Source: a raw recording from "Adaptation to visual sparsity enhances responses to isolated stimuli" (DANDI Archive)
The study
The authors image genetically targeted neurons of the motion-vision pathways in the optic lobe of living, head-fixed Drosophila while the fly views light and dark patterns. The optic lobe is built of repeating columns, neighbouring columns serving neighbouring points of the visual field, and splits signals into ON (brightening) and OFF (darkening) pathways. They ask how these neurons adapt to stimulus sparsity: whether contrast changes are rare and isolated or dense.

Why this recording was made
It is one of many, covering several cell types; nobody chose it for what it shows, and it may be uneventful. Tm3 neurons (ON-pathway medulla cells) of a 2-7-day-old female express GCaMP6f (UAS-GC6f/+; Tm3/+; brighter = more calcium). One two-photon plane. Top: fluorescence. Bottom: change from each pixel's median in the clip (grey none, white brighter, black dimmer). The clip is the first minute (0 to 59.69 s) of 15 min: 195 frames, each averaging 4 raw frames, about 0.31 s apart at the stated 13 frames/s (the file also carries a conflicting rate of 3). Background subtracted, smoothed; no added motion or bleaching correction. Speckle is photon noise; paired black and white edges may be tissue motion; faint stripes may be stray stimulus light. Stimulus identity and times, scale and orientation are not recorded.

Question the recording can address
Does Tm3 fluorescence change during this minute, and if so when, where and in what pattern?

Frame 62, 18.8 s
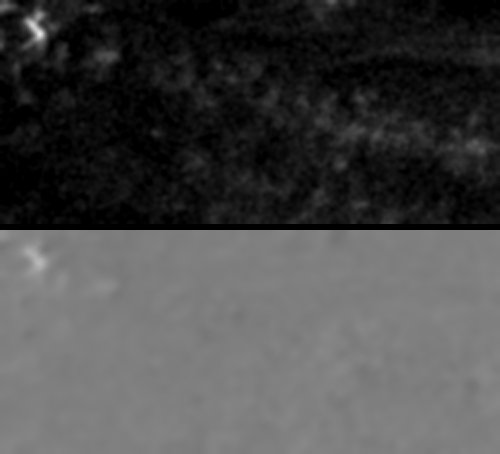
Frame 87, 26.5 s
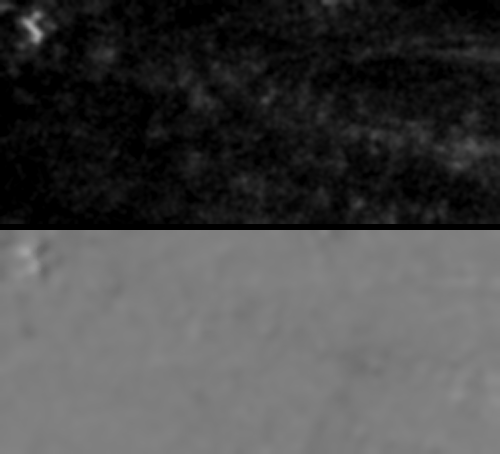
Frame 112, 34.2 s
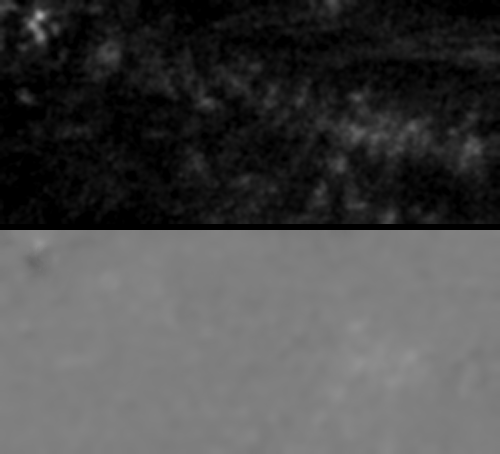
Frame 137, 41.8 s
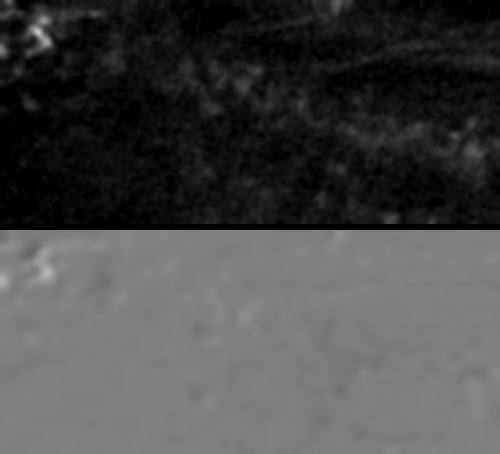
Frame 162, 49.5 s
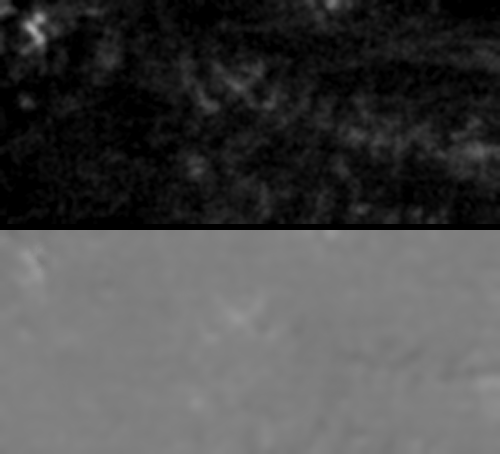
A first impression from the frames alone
The far half joins the passes in one direction only. Seen: rises at about 19.4, 31.4, 43.7 and 55.7 s start near the bright neurite and reach the far half. Rises at 12.6, 25.2, 37.2 and 49.8 s start nearer the middle, end at the neurite and leave the far half without a clear response. If an identical ON edge went to and fro, the same columns should be crossed both ways. From other work, direction selectivity is thought to arise in T4, downstream of Tm3, so a direction-dependent Tm3 response would be notable. Simpler inferences are that the return pass has a different polarity, shape or start point, or that the fly's own context suppresses the far half on the return.

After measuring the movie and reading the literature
Far half responds on outward sweeps only
In one fly, Tm3 cells in one half of the imaged band brightened on all four outward sweeps and on none of the four return sweeps, but what the fly saw is unknown and two other flies answered sweeps both ways, so a difference in what this half was shown is likelier than one-way cells.

Tests that matter most cannot be run: no stimulus log, no identical sweep in both directions, and only one minute of fifteen. One test that could be run came out against my first reading, and I have changed it.

Tm3 cells carry brightening signals through the medulla to T4, where direction selectivity is thought to arise (established knowledge; T4 inputs). The first reader saw outward passes reach the far half of the band and return passes leave it unmoved.

Passes are real: near and middle stretches rise about every 6.1 s, in alternating order, at times matching rises in a Mi1 fly (r=0.60). I infer a shared to-and-fro stimulus. The far half, both parts averaged, peaks at 1.68-2.34 robust SD on 4 of 4 outward passes and 0.34-0.60 on 4 of 4 returns (p=0.014, the minimum possible, uncorrected, passes chosen after viewing).

The return is weaker elsewhere too: 0.43 of outward in near, 0.59 in mid, 0.69 at the neurite. I first took the far half to be the same weakening lost in noise. Adding such a scaled response to moments without a pass gives values as low as seen with probability 0.002 or less (far1+far2; up to 0.038 for far1 alone). Off-schedule far events make this test somewhat too strict. So the loss is probably particular to the far half in these four returns.

Against it: far-half signals are faint even outward; far2 rises to 6.3 at 50.8 s and far1 to 2.3 at 25.2 s and 13.8 s, close to returns; wide windows shrink the asymmetry to 0.55-0.80; far2 led mid at 43.7 s.

Other flies do not show it. In Mi1, 32 of 32 position-returns respond, though its band-average return peak is about 0.85 of outward. In a second Tm3 fly 48 of 48 position-sweeps respond, two sweeps each way, ratio 1.01. Neither fly need view the same part of the screen.

Processing: single plane, four raw frames averaged, smoothed and registered. In-plane motion and bleaching do not explain alternation; focus change and a repeating sampling phase are not excluded.

Seen: alternating passes and a far-half loss in one fly. Untested: the cause. Likeliest (50%) is that the return does not brighten this half's visual field; chance or detection limit 20%; fly state 10%; direction-dependent gain or suppression 10%. Nearest opened paper, PMC13211874, treats direction selectivity in T4/T5; the source abstract is silent.

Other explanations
(1) Detection limit or chance with a generally weaker return, plus selection of passes after viewing: about 20%. FOR 4 passes per direction, low power (a full-size far response exceeds the chance threshold 65% of the time in far1, 42% in far2), off-schedule far events. AGAINST the gain test (probability 0.002 or less at the near and mid gains, far1+far2). (2) Fly state or gaze, differing by chance between passes: about 10%; no behaviour recorded, and it would have to fall on 4 of 4 returns. (3) Direction-dependent gain in Tm3 or its inputs, or surround suppression or adaptation that depends on sweep order: about 10%. FOR return weaker in near, mid and far. AGAINST a second Tm3 fly: 48 of 48 position-sweeps respond, two sweeps each way, ratio of the two directions 1.01 overall, 1.08 in the last third. (4) Tissue motion or focus: about 5%; in-plane shifts corrected, z not testable. (5) Bleaching: about 2%; passes alternate, so a steady loss cannot do this. (6) Sampling: about 3%; 6.1 s is about 20 averaged frames, so sampling phase could repeat by direction, but GCaMP6f decay should outlast one frame (inference).

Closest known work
Nearest opened: PMC13211874 (passages): C2/C3 feedback acts upstream of T4/T5 and shapes their direction selectivity; same circuit, but the effect is in T4/T5, and nothing in the passages shows Tm3 responses by direction. PMC5435463 (passages): connectome of T4 inputs Mi1 and Tm3; anatomy, no response to opposite sweeps. PMC8371135 (passages): Mi1/Tm3 as central T4 inputs in a schematic; data shown are on Tm9. What would be left as new: a Tm3 region answering one sweep direction only, in one fly, cause unknown.

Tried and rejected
Rejected after testing: my first conclusion that the far-half loss is a noise-limited version of a halved return. The earlier power test only asked how often a response beats chance; it did not ask whether the observed returns are lower than a scaled response. A check asks that, using 52 anchor moments outside passes; those include off-schedule far events (27-29 s), which make low values look rarer, so its means-based probabilities are probably too small. Shifting the return anchors by -3 to +2 frames leaves far1+far2 at 0.24-0.59; at +3 it rises to 1.02 (late far2 event at 50.8 s). Ratios of window means are meaningless where negative; peak ratios are used. Mi1: order along the band reverses on 8 of 8 passes from 12.9 s by sub-frame centroid only, since outward peaks mostly share one frame; the 7.1 s pass (slope -0.01) does not fit. Mi1 return/outward is 0.97 by position but about 0.85 for the band average (peaks 1.62, 1.75, 1.47, 1.69 against 1.99, 1.93, 1.98, 1.78), where returns spread more in time. Far1 and far2 correlate weakly with Mi1 (r 0.11 and 0.07; far1 shift-null 95th percentile 0.17).

